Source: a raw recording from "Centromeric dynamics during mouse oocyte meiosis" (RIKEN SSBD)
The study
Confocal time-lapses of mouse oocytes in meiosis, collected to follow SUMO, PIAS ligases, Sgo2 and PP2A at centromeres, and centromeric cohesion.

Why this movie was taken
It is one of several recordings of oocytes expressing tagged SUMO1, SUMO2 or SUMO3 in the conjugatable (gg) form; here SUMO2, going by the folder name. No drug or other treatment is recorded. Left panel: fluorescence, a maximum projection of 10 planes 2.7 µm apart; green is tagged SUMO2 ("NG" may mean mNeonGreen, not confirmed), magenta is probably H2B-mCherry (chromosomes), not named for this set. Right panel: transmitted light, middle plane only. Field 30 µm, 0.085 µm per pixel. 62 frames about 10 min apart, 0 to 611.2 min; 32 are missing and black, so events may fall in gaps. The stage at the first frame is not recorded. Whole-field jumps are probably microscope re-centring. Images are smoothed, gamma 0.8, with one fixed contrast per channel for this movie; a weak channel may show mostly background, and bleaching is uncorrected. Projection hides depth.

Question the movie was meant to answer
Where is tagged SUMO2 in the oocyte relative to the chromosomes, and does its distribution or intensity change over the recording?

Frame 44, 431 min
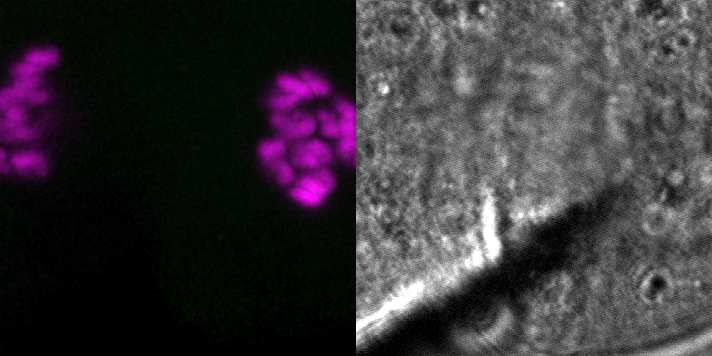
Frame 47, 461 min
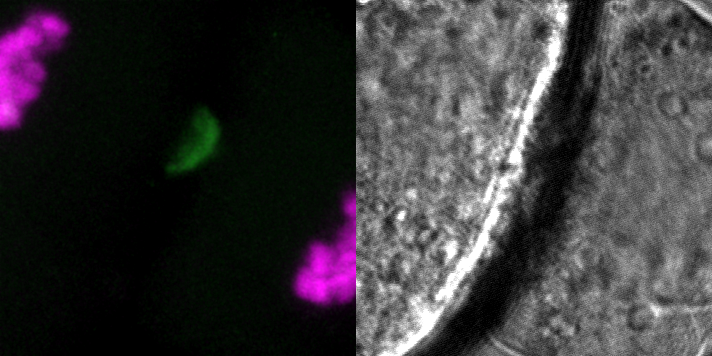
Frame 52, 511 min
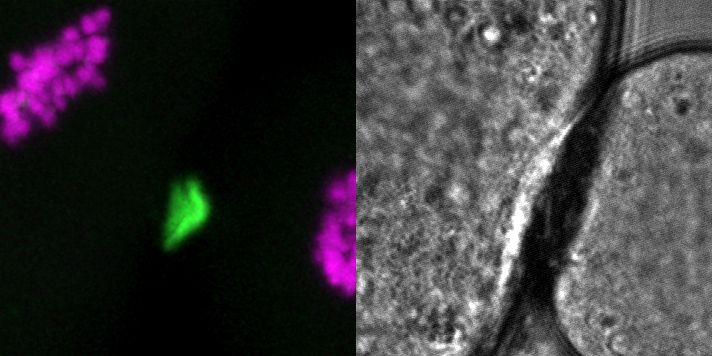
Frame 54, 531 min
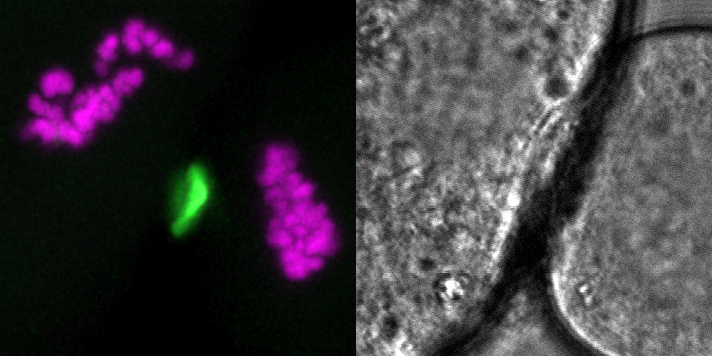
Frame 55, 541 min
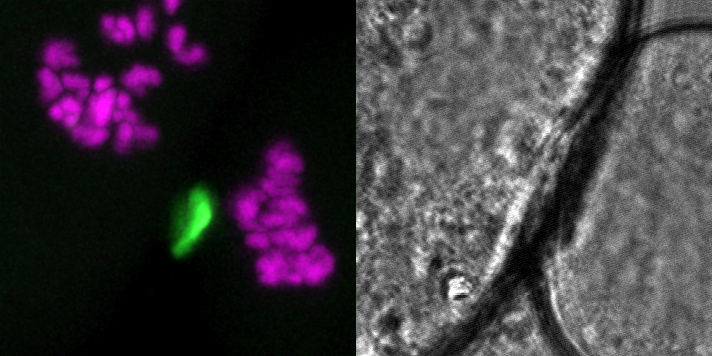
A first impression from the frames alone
The division-site SUMO2 pool is a polarised cup: its bright convex rim faces the presumed polar body and its fainter side faces the oocyte. Seen: from its first appearance the pool is a crescent, not a symmetric bar. It bulges toward the smoother cell, and its brightest ridge stays on that side as the shape changes from crescent to wedge to arc. The fainter flank always lies on the oocyte side. The polarity lasts about 90 min while chromosomes and field move, so a single viewing angle explains it poorly. Known: published work describes a cap-like, asymmetric meiotic midbody in mouse eggs. Inference: SUMO2 may mark such a cap, making SUMO a candidate for building or regulating a structure that separates egg from polar body. The notes record the bulge but do not treat the persistent polarity as a property of the structure.

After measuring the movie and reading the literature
SUMO at egg division site looks lopsided
As a mouse egg pinches off its tiny sister cell, a tagged SUMO protein gathers at the division site and looks lopsided towards the small cell in 3 of 5 eggs that could be measured, a shape that fits a known egg-specific cap but that a tilted ring seen in a flattened image could also give.

Three of five measurable division-site pools, the main movie included, look lopsided towards the polar body. One does not, and one is mixed. The main limit comes first: these are flattened images, and a symmetric ring, tilted and projected with the same 2.7 µm steps, gave an equally strong polarity, in one direction or the other, in 81% of simulated cases.

When a mouse oocyte extrudes its first polar body, the cells stay joined by a bridge whose core is the midbody. In this oocyte tagged SUMO2 is missing from the midzone just after the chromosomes part (frame 44), has gathered by frame 47, and brightens. In all seven readable frames its bright ridge is shifted towards the polar body by 13-18% of the width and bows that way by 0.7-1.9 µm. This precedes clipping and survives changes of threshold and axis. The first reader's description of the image therefore holds. The argument that a single viewing angle explains it poorly does not, because the division line turned by only about 10°.

SUMO2 L8 and SUMO3 L22 repeat it; SUMO2 L16 shows no such polarity in 8 frames; SUMO2 L9 shows it in one of three, cut by the image edge. SUMO1 L2 shows no finished polar body. Chromosome masses show that brightness ratio or bow alone proves little, though none of 21 met both criteria. A flat tilted disc almost never mimics the shape, a cup nearly always does, and even a uniformly bright cup gives the brighter face. Thus extra SUMO on that face is not shown. Rings of random direction would face the polar body in three of three clear cases one time in eight.

The ordinary explanation is that tagged SUMO2/3 sits on the meiotic midbody and follows its known form: a published MKLP1 and RACGAP1 cap protrudes towards the polar body. PRC1-like curved discs, suggested by double ridges in L22 and parts of L8, fit as well. In L8 alone the shape lasts to about 150 minutes after anaphase, beyond the published cap's 2 h 20, under different conditions.

SUMO at somatic midbodies is known. In mouse oocytes endogenous SUMO-2/3 was seen only on chromosomes at anaphase I, with telophase not listed. My searches returned no paper on SUMO at the meiotic cap, and the source paper could not be read. What is seen is shape and timing. Conjugation, endogenous protein, substrate and any building role are untested. Thin sections with MKLP1, PRC1 and tubulin, plus non-conjugatable SUMO2, would decide.

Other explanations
(1) Projection of a tilted symmetric ring: about 30%. For: 81% of simulated rings mimic it in either direction; fixed tilt would persist; L16. Against: same direction in 3 of 3 clear pools, weak (1 in 8). (2) SUMO on PRC1/MKLP2-like discs or arms, concave on the PB side, rather than the centralspindlin cap: about 30%, overlapping with the best explanation. For: two ridges about 0.9-1.4 µm apart in L22 f61/f63 and parts of L8. Against: single peaks in the main movie; the same ridges could be a ring seen obliquely. (3) Flat tilted disc: about 3% (1% of runs). (4) Passive bending of a uniformly labelled pool by the two cells: about 20%, not excluded; uniform cups reproduce the brightness bias. (5) Overexpressed or unconjugated tag trapped in the dense bridge: about 15%, compatible with any shape; control movies not listed. (6) Clipping or bleed-through as the source: rejected, though clipping at 160 shrinks the bow and brings L8 f58 to -0.04.

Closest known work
Nearest: PMC10654508 (opened): mouse oocyte meiotic midbody with an MKLP1 and RACGAP1 cap always protruding towards the polar body, lost when division is made symmetric by compression. Same place and direction; SUMO is not mentioned in the passages read. Left as new: only that tagged SUMO2/3 shows a similar outline in 3 of 5 pools. PMC10602078 (its preprint, opening only). PMC13689505 (opened by find): review of the ring-cap midbody, no SUMO passage returned. PMC7390632 (opened): SUMO accumulates at the somatic midbody; SUMOylated KIF4A promotes abscission; no such polarity in the passages read. PMC11496499 (opened): endogenous SUMO-2/3 in mouse oocytes at anaphase I only on chromosomes; telophase not listed. PMC4616058 (opened): SENP3 between separating chromosomes at anaphase-telophase I; a SUMO protease, not SUMO. PMC6679583 (opened): SUMO needed for BUB-1 between segregating chromosomes in C. elegans oocytes; no cap in the passages read.

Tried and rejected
My first argument, that bow and constant direction carry the case: withdrawn, since bow alone varies widely in chromosome masses and tilted rings can give both. 'A single viewing angle explains it poorly': not supported, the division line barely turns. Brighter PB face as a molecular polarity: not needed, uniform cups give it. Saturation and bleed-through as the source: rejected. Flat disc: disfavoured. Two layers in the main movie: seen by eye, not resolved in profiles. A claim for all oocytes: rejected by L16. SUMO1 comparison: not testable in L2. Axis estimates by eye replaced by chromosome centroids; some chromosome groups are edge-cut, and angles reach 48° in L22 f57 and 50° in L16 f45.

